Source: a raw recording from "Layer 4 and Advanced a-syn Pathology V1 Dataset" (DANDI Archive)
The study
Alpha-synuclein preformed fibrils, which seed Lewy-like aggregates, were injected into mouse primary visual cortex (V1). Neuronal calcium was then imaged in vivo, in layer 4 (Scnn1a-Cre:GCaMP8s mice, 3-6 months after injection) and at an advanced stage (Thy1-jRGECO1a mice, 11-13 months).

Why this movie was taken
It is one of many runs collected to follow V1 activity. This is a spontaneous run from live Scnn1a-Cre:GCaMP8s mouse 1270, 6 months after injection; whether it received fibrils or was a control is not stated. Two-photon imaging; GCaMP8s, mainly in layer 4 excitatory neurons, brightens when they fire and does not label aggregates. Left: fluorescence, fixed contrast. Right: dF/F of the same field against each pixel's 30th percentile in this clip, black 0% to white +83%; fine speckle is noise and embossed edges are tissue motion. Raw rate 10 Hz, 4 frames averaged, so 0.4 s per frame; 150 frames, 0-59.6 s, an excerpt (raw frames 68-667 of 3000). Rigidly aligned, smoothed and downsized; bleaching not corrected. Brief events are blurred by averaging. Scale, depth and behavioural state are not given; orientation may be rotated or mirrored.

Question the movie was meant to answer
What spontaneous calcium activity, if any, do the labelled V1 neurons show during this minute, and where and when in the field does it occur?

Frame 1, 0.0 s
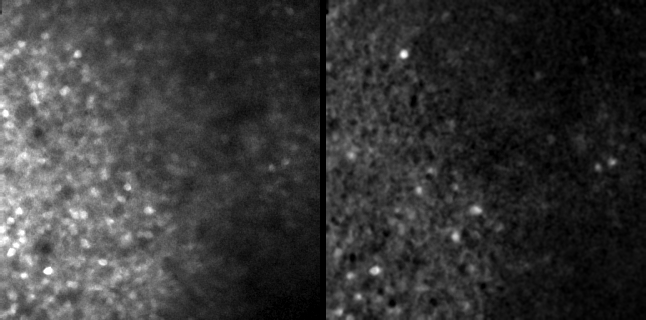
This is the excitatory network of primary visual cortex in a living mouse, seen through its layer 4 neurons. These cells receive visual input from the thalamus, excite one another locally and pass signals on, chiefly to layer 2/3, while inhibitory interneurons, unlabelled here, restrain them. When a neuron fires, calcium enters through voltage-gated channels and binds GCaMP8s, so the soma brightens and then fades as calcium is cleared. This run asks what the cells do without a programmed stimulus. Elsewhere, fibril-seeded alpha-synuclein has been linked to altered synapses and excitability, but this animal's treatment is unstated and aggregates are invisible, so pathology cannot be read from these cells.

At this moment the network is sparsely active. Around ten compact, soma-sized spots stand above their own baselines, most within the densely labelled side of the field, plus a neighbouring pair in the dim region, while most other labelled cells sit near rest. Resting brightness is a poor guide to firing: many bright somata show little dF/F. The dim side probably reflects weaker expression, a different depth or poorer optical access, so fewer detected cells there need not mean quieter cortex. The rounded dark gaps among the somata are probably blood vessels. One frame cannot say whether the active cells just fired or are already decaying.

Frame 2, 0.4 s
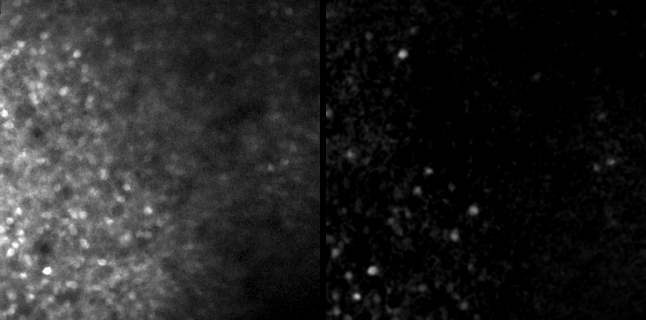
The same sparse set of neurons stays active while the diffuse signal around them falls. Nearly every soma that stood out before is still above baseline 0.4 s later, at lower dF/F, including the pair in the dim region, which fades more. This would fit calcium being cleared after earlier spikes, because GCaMP8s decay is slow enough to carry signal into the next averaged frame, though continued weak firing would look similar. No new group of cells is clearly recruited; one soma low in the densely labelled region gains signal relative to its surroundings, against the general fall.

The signal between cells drops by about 10-15% on the dense and dim sides alike. It could be shared neuropil calcium, in dendrites and axons, subsiding after population activity just before the clip. The tissue moves too little, a small fraction of a soma, to explain this directly, although a focus or light-level change would also lower everything together. Part of the somatic fading is loss of this shared signal rather than the cell's own calcium.

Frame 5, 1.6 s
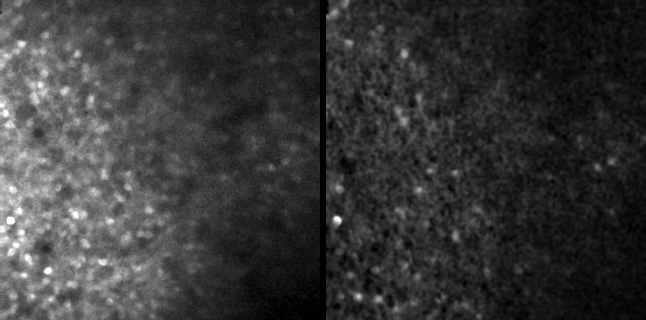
The active set of neurons is turning over while calcium rises more broadly around it. A soma in the densely labelled region that was quiet at 0.4 s switches on by 1.2 s and stays strongly bright at 1.6 s, as expected if a burst of spikes drove calcium in faster than it could be cleared. A small cluster of somata higher in that region joins at 1.6 s. Meanwhile several cells active earlier, including two prominent ones at the region's lower side and its edge, have faded toward their surroundings, consistent with calcium clearance after firing stopped. The pair in the dim region persists, so those cells probably keep firing weakly.

The diffuse signal climbs from 0.8 s by a similar fraction everywhere, about 15-20% over its level at 0.4 s, in dense and dim tissue alike. The dF/F panel damps dim areas, so it understates the rise there. Many quiet somata brighten less than the tissue between them, which a simple light-level change would not produce. This fits shared neuropil activity, perhaps synaptic drive reaching many dendrites and axons while few somata fire.

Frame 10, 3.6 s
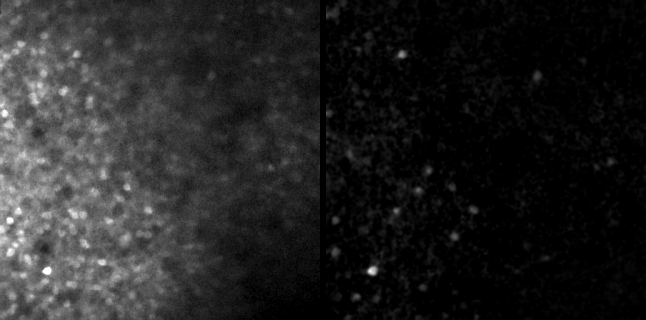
Activity passes between small sets of layer 4 neurons, some of them firing again, without a visible population burst. The strongly active soma from 1.6 s stays bright at 2.0 s, then fades over about 1.5 s, as expected when its burst ends and calcium is cleared. The upper cluster is lost by 2.4 s. The soma near the edge of the dense region that was prominent at 0 s partly recovers from 2.4 s, a dim-region cell stands out at 3.2 s, and a low dense-region soma that had faded since the start jumps between 3.2 and 3.6 s. That fast rise fits spike-driven calcium entry in a fresh burst. An upper soma stays above baseline throughout, probably through repeated firing.

The diffuse signal falls by 2.4 s, rises until 3.2 s, then drops by about 13-15% across dense and dim tissue within one frame while several somata persist. The tissue barely moves and cell outlines keep their contrast, so neuropil calcium is the likelier source. In mouse V1, neuropil fluctuates coherently over at least 200 µm (PMC5519560), and GCaMP8 sensors give strong neuropil signals (PMC10060165).

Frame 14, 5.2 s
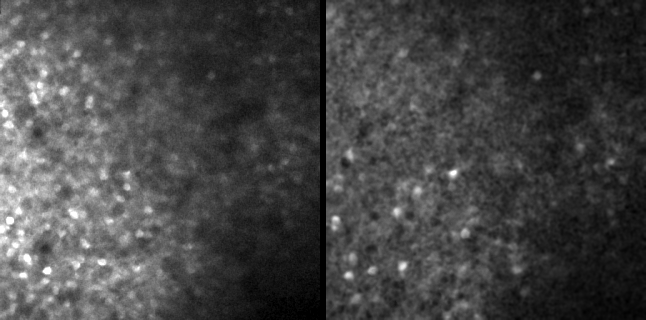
The layer 4 network moves from a quiet spell into a broader rise in activity, the first here in which new somatic firing and a strong diffuse increase come together. Through 4.4 s only a few cells stay above baseline, and the low soma that fired at 3.6 s fades gradually, as calcium clearance predicts. From 4.8 s the signal between cells climbs, reaching about a quarter above its clip baseline by 5.2 s on the dense and dim sides alike. A soma near the dense region's edge appears faintly at 4.8 s and is strongly bright at 5.2 s, while several lower cells switch on or strengthen, so spikes probably accompanied a shared synaptic drive.

Small round spots in the dense region stay dark in dF/F amid the rise, probably somata that did not fire. A uniform light change would have lifted them too, so this supports neuropil calcium. The paired bright and dark edges beside one soma suggest small movement rather than firing there.

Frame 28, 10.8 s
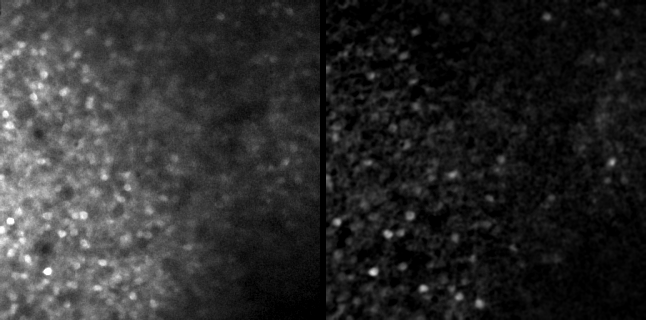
Layer 4 activity builds into a broad recruitment between 8 and 10 s, the largest so far, though cells still join at different moments rather than in one shared burst. The soma near the edge of the dense region stays strongly bright from 5.2 to 8.8 s, longer than clearance after one burst should last, so it probably kept firing. A soma in the upper dense region flares at 8.0 s and fades by 10.0 s, resembling a single brief burst. Lower in that region, one cell strengthens by 8.0 s, two more light up by 8.8 s and another pair by 10.0 s, while an earlier active neighbour declines. A dim-region soma persists throughout and strengthens markedly around 9 s.

The diffuse signal rises with them, peaking near 9.2 s at about a quarter to a third above baseline in dense and dim tissue, so strong neuropil activity and somatic recruitment coincide. It then falls, steeply between 10.4 and 10.8 s. The tissue shifts by a fraction of a soma around 9-11 s, which leaves embossed edges, so the count of weakly bright cells at the peak is uncertain. Several somata outlast the fall.

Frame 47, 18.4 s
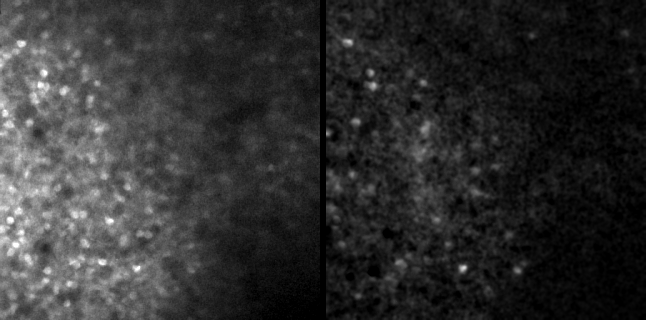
The layer 4 network hands activity from one set of neurons to another, passing through a marked lull with no population burst. The lower group active at 10.8 s declines by 12.0 s and is nearly gone by 13.2 s, along with the persistent dim-region soma. A cell at the outer margin of the dense region instead strengthens by 13.2 s, stays bright through 17.2 s and has faded by 18.4 s, so it probably fired repeatedly. A lower soma switches on at 16.4 s and stays bright, while an upper pair strengthens and several other cells join by 18.4 s.

The diffuse signal sits about 10% below its clip baseline across dense and dim tissue at 12.0-13.2 s, then returns on both sides from 13.6 s. Few somata are active during this trough and for several seconds after, so local drive was probably low as well. The margin cell's opposite rise shows that one neuron can fire through it. Two formerly active lower somata now sit darker than their surroundings, consistent with ended firing. By 18.4 s a mid-dense patch brightens, which could be local neuropil calcium.

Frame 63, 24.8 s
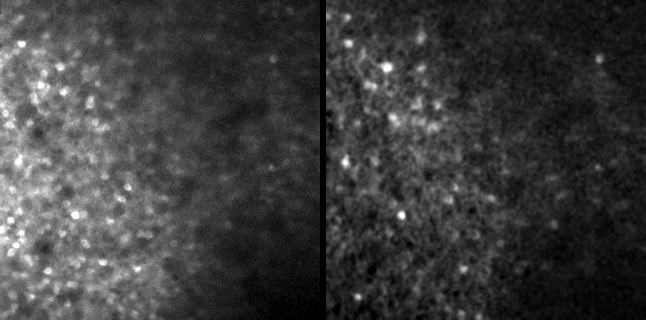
Layer 4 activity keeps passing between small sets of neurons, then broadens in the upper dense region. The margin cell low in the field fades after 19.6 s, and a cell near the dense edge peaks at 20.4 s and declines, as expected when brief firing stops and calcium is cleared. A soma on the opposite side of the dense region is active from 20.4 to 24.8 s, so it probably fires repeatedly. One low cell brightens at 19.6 s, decays, then brightens again at 23.6 s, suggesting two separate bursts.

At 21.6 s the diffuse signal dips in the upper field of both dense and dim sides while the lower field holds and several somata persist. The cells do not shift or lose contrast, so this looks like a regional ebb of neuropil calcium rather than silencing of the network. By 24.8 s an upper soma switches on strongly, a loose cluster below it brightens and a distant dim-region cell joins. The diffuse rise is larger in the upper than the lower dense tissue, so local synaptic drive could link them. The patch at 18.4 s partly becomes soma-sized spots, so it was probably not purely neuropil.

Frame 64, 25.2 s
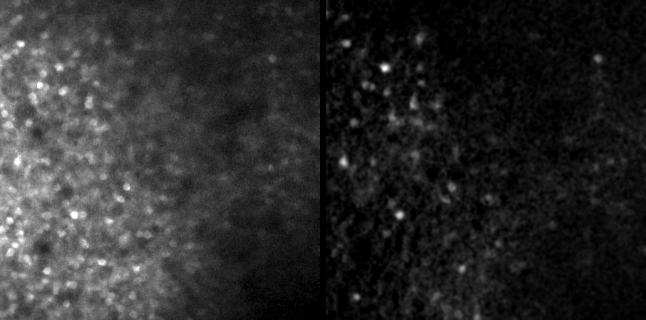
The same few layer 4 neurons stay active while the signal around them collapses within 0.4 s, so this is probably not a network-wide silencing. The upper soma that switched on at 24.8 s remains the strongest, and the cell on the opposite side of the dense region, the low cell and the distant dim-region cell also stay above baseline, through continued firing or calcium not yet cleared. The loose cluster below the upper soma fades more but is still visible.

The diffuse signal falls on both dense and dim sides, by about 15% in the upper field but only about 5-10% lower down. The loss is therefore largest where the rise at 24.8 s was greatest. The somata shift together by well under a tenth of a cell width and keep their contrast, so subsiding neuropil calcium explains the fall better than focus. One soma near the dense edge becomes rounder and slightly clearer against the fall, but the crescent beside it suggests displacement, so new firing there is uncertain.

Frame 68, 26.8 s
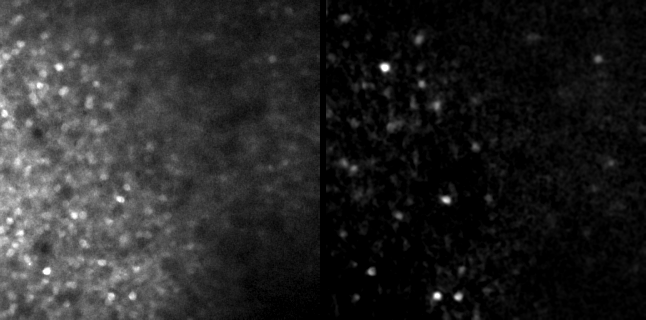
Layer 4 neurons recruit a new small set while the earlier low cell falls silent. A soma near the dense edge is clearly on at 25.6 s, peaks around 26.0-26.4 s and is only slightly weaker at 26.8 s. Low in the dense region, two cells close together begin to brighten at 25.6 s and climb steeply through 26.0 to 26.4 s, while a third jumps at 26.0 s. Shared input or local excitation could link the three, but one near-coincidence does not show it. The low cell active at 25.2 s dims over about 1.5 s, as calcium clearance predicts, while the upper soma stays strongly bright, probably through repeated firing.

The diffuse signal rises briefly at 25.6 s, then sinks by 26.8 s. The new somata hold against that fall, so they are not simply part of it. The crescent I attributed to displacement at 25.2 s lies where the edge soma then lights up, so it may have been the start of that cell's activity.

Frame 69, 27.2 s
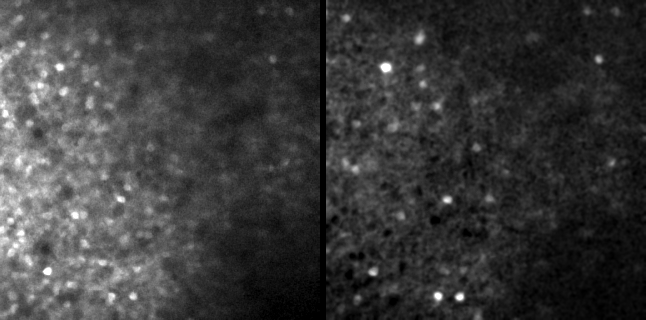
The same small set of layer 4 neurons stays active while the signal between cells rebounds within 0.4 s, with no clear recruitment in the dense region. The upper soma remains strongest, and the close pair low in the dense region holds its brightness, so these cells probably keep firing, although calcium not yet cleared could also sustain them. The edge soma gains little as its surroundings rise, so its own excess has probably begun to decay. In the dim region, the distant cell brightens and two faint somata emerge near the upper margin, possibly through weak firing.

The diffuse rise reaches both sides, about 13-18% across most of the field and least, about 10%, in the lower dim tissue. Several soma-sized spots low in the dense region fall below the signal around them, as expected of quiet cells amid active neuropil. The somata keep their contrast and shift by only a small fraction of a cell, so a shared neuropil rise is the likelier reading, though its synaptic source cannot be seen.

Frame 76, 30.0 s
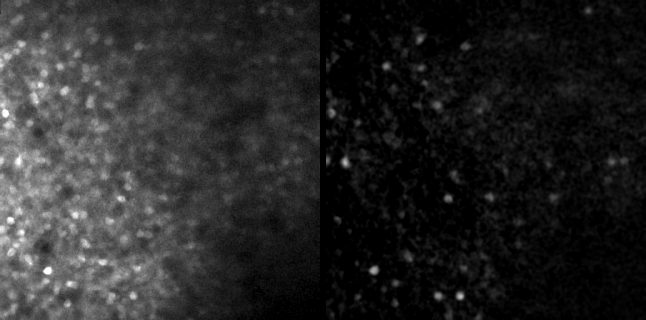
The active layer 4 set is winding down, with a few cells strengthening again. The upper soma stays strongly bright through 28.0 s, then fades over about 2 s, as expected when sustained firing ends and calcium is cleared. The close pair and the edge soma decline gradually too, and the distant dim-region cell is lost by 28.8 s. Against this, a low dense-region soma strengthens to a peak at 28.0 s before fading, and a neighbour of the upper soma flares briefly, so both probably fired new bursts. The soma at the outer margin, on the side away from the dim region, was active from 20.4 s and had waned; it brightens again by 28.8 s and more at 30.0 s despite darker surroundings, which favours renewed firing.

The diffuse signal ebbs over about 2 s rather than collapsing, a decline that calcium clearance could produce. By 30.0 s the dense side has returned to baseline while the upper dim side stays several per cent above it. Neuropil activity may therefore be quieting unevenly, although a small tilt cannot be ruled out.

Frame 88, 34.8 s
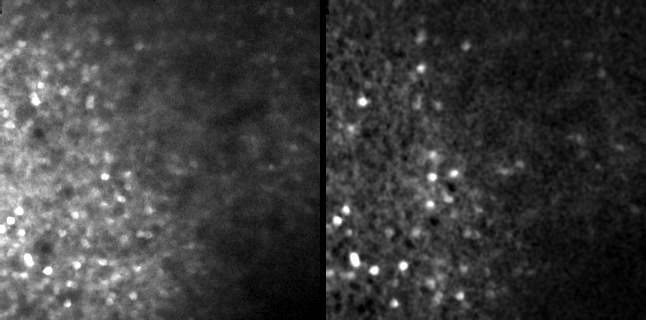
The layer 4 network builds into one of the broader recruitments so far, concentrated in the lower and middle dense region. A soma at the outer margin switches on by 30.8 s and fades over about 3 s, as calcium clearance predicts. It is bright again at 34.8 s, beside a newly active neighbour, suggesting a second burst. An elongated spot low in the region, perhaps two touching cells, strengthens from 30.8 s. An upper soma appears at 32.4 s and a lower one at 32.8 s; all three remain active, probably through repeated firing. The margin cell active at 30.0 s is lost by 32.4 s.

Between 34.0 and 34.8 s, two mid-dense somata light up as the diffuse signal rises, by a similar fraction on the dense and dim sides. Shared synaptic drive could join them, but the dark patches beside neighbouring cells suggest some movement too. The dip at 31.6 s is deepest in the upper and middle dense tissue, leaves several somata visible and reverses by 32.4 s. The tissue does not shift or blur during it, so it probably reflects a brief ebb of neuropil calcium rather than silencing or defocus.

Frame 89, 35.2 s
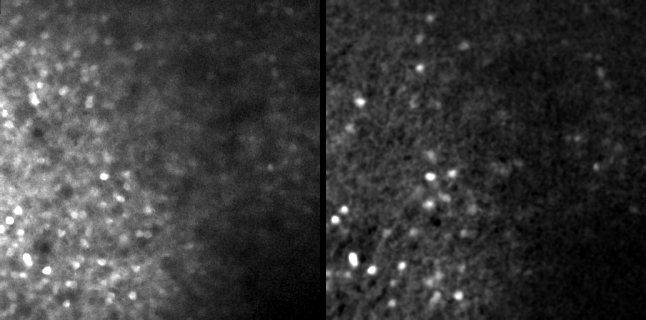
The same broad set of layer 4 neurons stays active, and recruitment has largely paused. The margin pair, the elongated spot and its low neighbour hold their brightness, so they probably keep firing, although 0.4 s is too short to rule out calcium not yet cleared. The two mid-dense somata that lit up by 34.8 s remain bright, one fading slightly, and a cell low in the dense region dims a little more, as if its burst has ended. One weak soma emerges near the upper edge of the field, possibly through light firing.

The signal between cells holds steady across the dense side and eases only in the middle and lower dim tissue, so the neuropil activity that accompanied this recruitment probably continues. A thin, curved process now shows faintly above the low active soma. It could be a neurite carrying calcium, but it may only have come into focus, and its parent cell is unclear.

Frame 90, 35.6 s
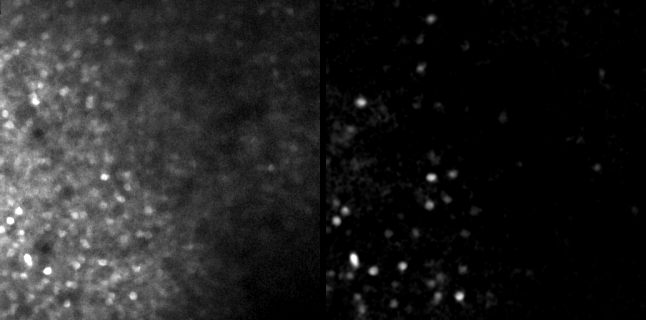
The same layer 4 neurons stay active while the signal between them collapses across the field within 0.4 s, so the cells have not been silenced together. The elongated spot remains strongest, and its low neighbour, the margin pair and the two mid-dense somata all stay well above baseline. Their dimming is probably mostly the loss of shared haze lying over each soma, plus some calcium clearance, and it cannot be read as firing ending. One mid-dense companion fades more than its neighbour, so its burst may be over. The soma near the upper edge of the field instead holds its signal against the fall, which strengthens the case that it fired.

The fall, close to a fifth, takes in the dim side slightly more than the dense side. The somata shift by less than a twentieth of their width and stay equally sharp, so a rapid end of neuropil activity is likelier than defocus. In fly visual neurons, jGCaMP8s has a half-decay near 0.2 s (PMC10060165), fast enough to allow it. The thin process I noted at 35.2 s is no longer visible, so it remains weak evidence for neurite calcium.

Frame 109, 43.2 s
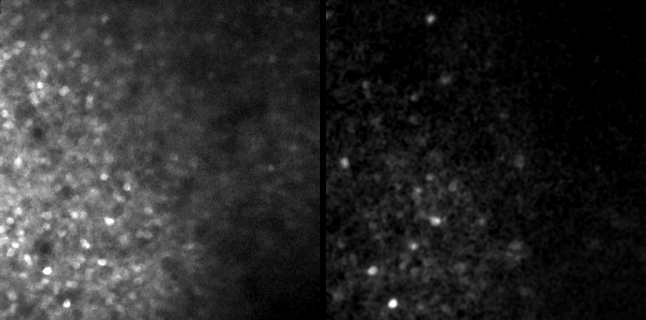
The earlier broad set of layer 4 neurons shuts down, and a smaller, mostly different set takes over cell by cell. The margin pair fades and is lost by 39.2 s, while the elongated spot, with a neighbour that lights up beside it at 36.0 s, is gone by 40.8 s. This decline outlasts the diffuse fall, which bottoms near 36.4 s at about 10-15% below baseline, so it probably includes real calcium clearance.

A soma low in the dense region then jumps at 38.4 s and stays bright through 43.2 s, longer than one burst should last, so it probably keeps firing. An outer-margin cell joins by 40.8 s. A cell at the dense edge flares at 40.0 s, stays bright to about 41.6 s and then fades, suggesting a short run of spikes. The low neighbour of the elongated spot disappears, then brightens again at 42.0 s, and a mid-dense cell seen weakly at 39.2 s returns strongly at 43.2 s, so both probably fire separate bursts.

The diffuse signal returns by 39.2-40.8 s, somewhat more on the dense side, as neuropil activity there would produce. It dips at 42.0 s while new somata brighten, so somatic firing and the shared signal can part company.

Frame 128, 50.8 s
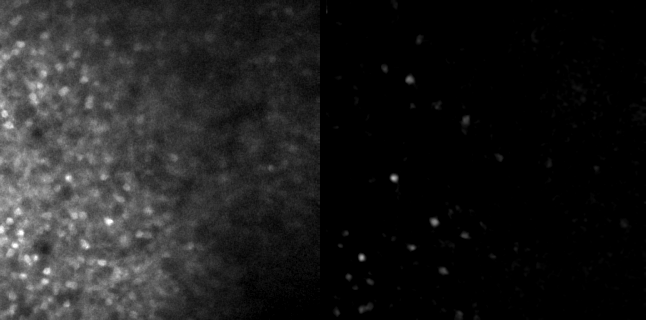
The layer 4 network recruits one of its larger active sets of the clip, then winds down to scattered cells. By 44.4 s three low and mid-dense somata already active have strengthened and an outer-margin cell has switched on. By 45.6 s a mid-dense soma flares, and cells in the upper dense region and near its edge join, even as the haze falls around many of them, so they are not simply brightened by it. This mid-dense soma was also one of those bright at 34.8 s, so it fires in separate episodes. Its flare is mostly gone by 47.2 s, like one brief burst, and the low soma active since 38.4 s fades over several seconds as calcium clears.

The edge soma stays bright through 49.6 s, probably by repeated firing. A neighbouring low cell rises from 48.4 s, and new mid-dense and upper somata light up at 50.0-50.4 s and still stand out at 50.8 s, which favours real firing. The diffuse signal pulses at 48.4 s, falls at 48.8 s, returns mainly in the upper field at 49.6-50.4 s and drops everywhere at 50.8 s. These regional pulses, with the cells staying in register, fit waxing and waning neuropil activity.

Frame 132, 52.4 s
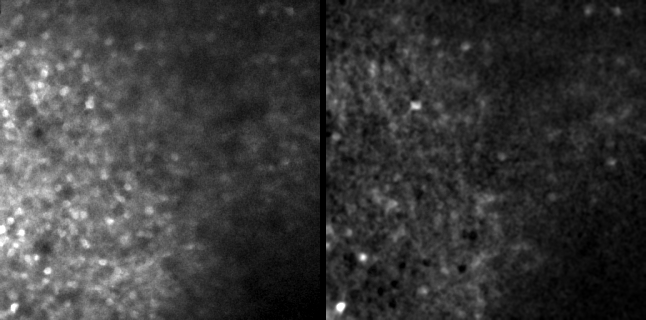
Layer 4 neurons active at 50.8 s wind down together, then a new pair takes over as the signal between cells rebounds. The mid-dense and upper somata fade steadily through 51.6 s while the haze around them stays flat, so this decline is probably real calcium clearance. One low dense-region soma instead brightens by 51.6 s and stays bright, favouring renewed spikes.

At 52.0 s a cell in the outer lower corner lights up and reaches among the strongest dF/F in the field by 52.4 s, as a burst would produce. An upper dense soma also brightens over these two frames, but the dark edge beside it leaves displacement possible. Two faint cells near the dim region's upper margin emerge at 52.4 s, as they did at 27.2 s during another haze rebound; they may fire weakly with it or merely share its rise.

The rebound lifts dense and dim tissue alike, by about a quarter over 0.8 s, while the tissue shifts by only a few per cent of a soma's width. Several low somata stay darker than their surroundings, as expected of quiet cells within active neuropil, so a shared synaptic drive is the likelier cause, with a small optical part possible.

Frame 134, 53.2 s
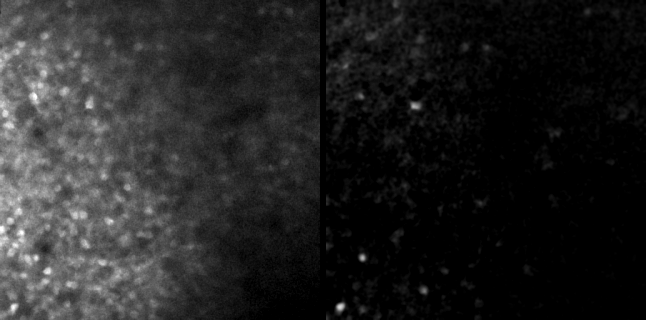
A few layer 4 neurons stay active while the signal between cells collapses over 0.8 s, so the network is not silenced as a whole. The outer-corner soma remains among the strongest, and the low dense-region soma dims but stays well above baseline, through continued firing or calcium not yet cleared. Another low cell, faint at 52.4 s, brightens by 52.8 s and persists against the fall, which favours new spikes. A small upper soma also emerges by 53.2 s, perhaps through light firing.

The upper soma whose dark edge made me suspect displacement outlasts the haze, which strengthens the case for firing, though a sustained shift could still contribute. Two somata that round up at 52.8 s, one near the dense edge, fade by 53.2 s, too briefly to call bursts.

The collapse leaves some haze in the upper dense region and falls furthest on the dim side. Cell outlines keep their contrast, so this looks like neuropil calcium subsiding unevenly, with little need for refocusing. The faint pair at the dim region's upper margin fades with it, so its signal may have been mostly that shared haze.

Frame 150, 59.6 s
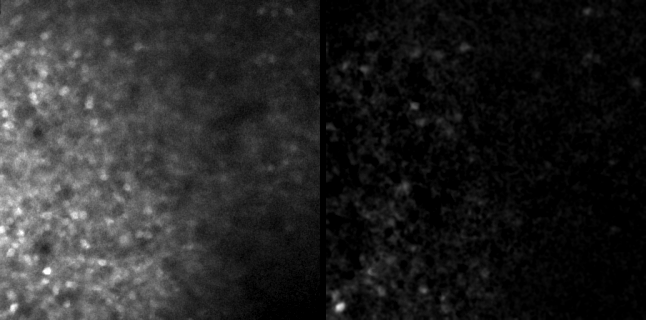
Layer 4 activity contracts to a few neurons as the excerpt ends, with no population burst. The outer-corner soma stays above baseline from 52.0 s to the end; its signal decays until about 57.2 s and then climbs again by 58.8-59.6 s, so it probably fires a fresh burst. The low dense-region soma also lasts through 58.4 s, then sinks into its surroundings by 59.6 s. Its excess over nearby tissue shrinks gradually, so its firing has probably tapered off.

The small upper soma, faint at 53.2 s, brightens strongly by 56.4 s, weakens and is gone by 59.6 s. It remains visible through the field-wide collapse at 57.6 s, which supports a real burst. The other upper soma fades, nearly vanishes in that collapse and partly returns at 58.4 s, so renewed firing is uncertain.

Haze collapses and returns twice while active somata persist and cells stay in register, which fits neuropil calcium better than movement. The whole field also sits below its clip baseline for much of this stretch, which hides weakly active cells in dF/F. Across this minute, spontaneous activity is sparse, staggered and mostly detected on the densely labelled side.

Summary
Layer 4 excitatory neurons receive thalamic input, excite one another and drive layer 2/3, while inhibition limits how many fire. GCaMP8s reports calcium entering with spikes and its slower clearance. Over this minute, small changing sets of somata were active. About ten stood out at 0 s, and others joined or fired again by 1.6-3.6 s. Activity broadened at 5.2 s and grew to a wide recruitment at 8-10 s, when the diffuse signal also reached its highest, about a quarter to a third above baseline. A lull followed at 12-18 s. An upper soma switched on by 24.8 s, and a close lower pair brightened from 25.6 s. Broader recruitment built by 34.8 s, and another larger set formed around 44.4-45.6 s. By 59.6 s few cells remained above baseline, chiefly an outer-corner soma that had just brightened again. Brief flares and long plateaus probably reflect single bursts and repeated firing. The diffuse signal repeatedly fell and returned by similar fractions in dense and dim tissue while active somata persisted (25.2, 35.6, 53.2 s). Cells moved by only a small fraction of their width and kept their contrast, and quiet somata followed less than the tissue between them. Shared neuropil calcium is therefore its likelier main source, with a smaller optical part possible.

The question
The movie answers this partly. The labelled neurons are spontaneously active: sparse, staggered somatic events occur throughout the clip, with no single-frame population burst. Roughly two thirds of the clearly active spots lie in the densely labelled region, with the rest in dimmer tissue (0.0, 10.8, 27.2 s). The clearest frames are 27.2 s, for the upper soma and the low pair, and 35.6 s, where many somata outlast the haze. Broader recruitment occurs near 8-10, 34.8 and 44.4-45.6 s; activity is least at 12-18 s and near the end. The count at 9-10 s is inflated somewhat by small tissue movement. Spike counts, true silence and the exact share of neuropil remain uncertain because of averaging, movement and the clip-based baseline. Uneven labelling or optical access may explain the regional bias. Pathology cannot be inferred.

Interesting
1. Many neurons recur. One low dense-region soma, part of the close pair at 27.2 s, also stands out at 10.8 and 35.6 s, and more than half of the clearly active cells crossed threshold in at least two separate episodes. Activity is shared rather than carried by a few cells: the top tenth made up about a fifth of it. I am moderately sure of this, because noise can split one episode into two; tracking all 3000 raw frames, with spike inference, would test it.

2. Nearby somata sometimes switch on nearly together, as three did at 25.6-26.0 s. They may share input or excite one another. My confidence is low, because chance could align them. Motion-corrected, neuropil-subtracted traces compared with time-shuffled data, then paired recordings, would help.

3. One low soma stays among the brightest in raw fluorescence through most of the clip, yet its dF/F varies and is near baseline at 59.6 s. High expression, frequent firing or raised resting calcium could explain this. I am fairly sure of the pattern and unsure of the cause. A calcium-insensitive co-label, targeted recording and later aggregate staining could separate these.

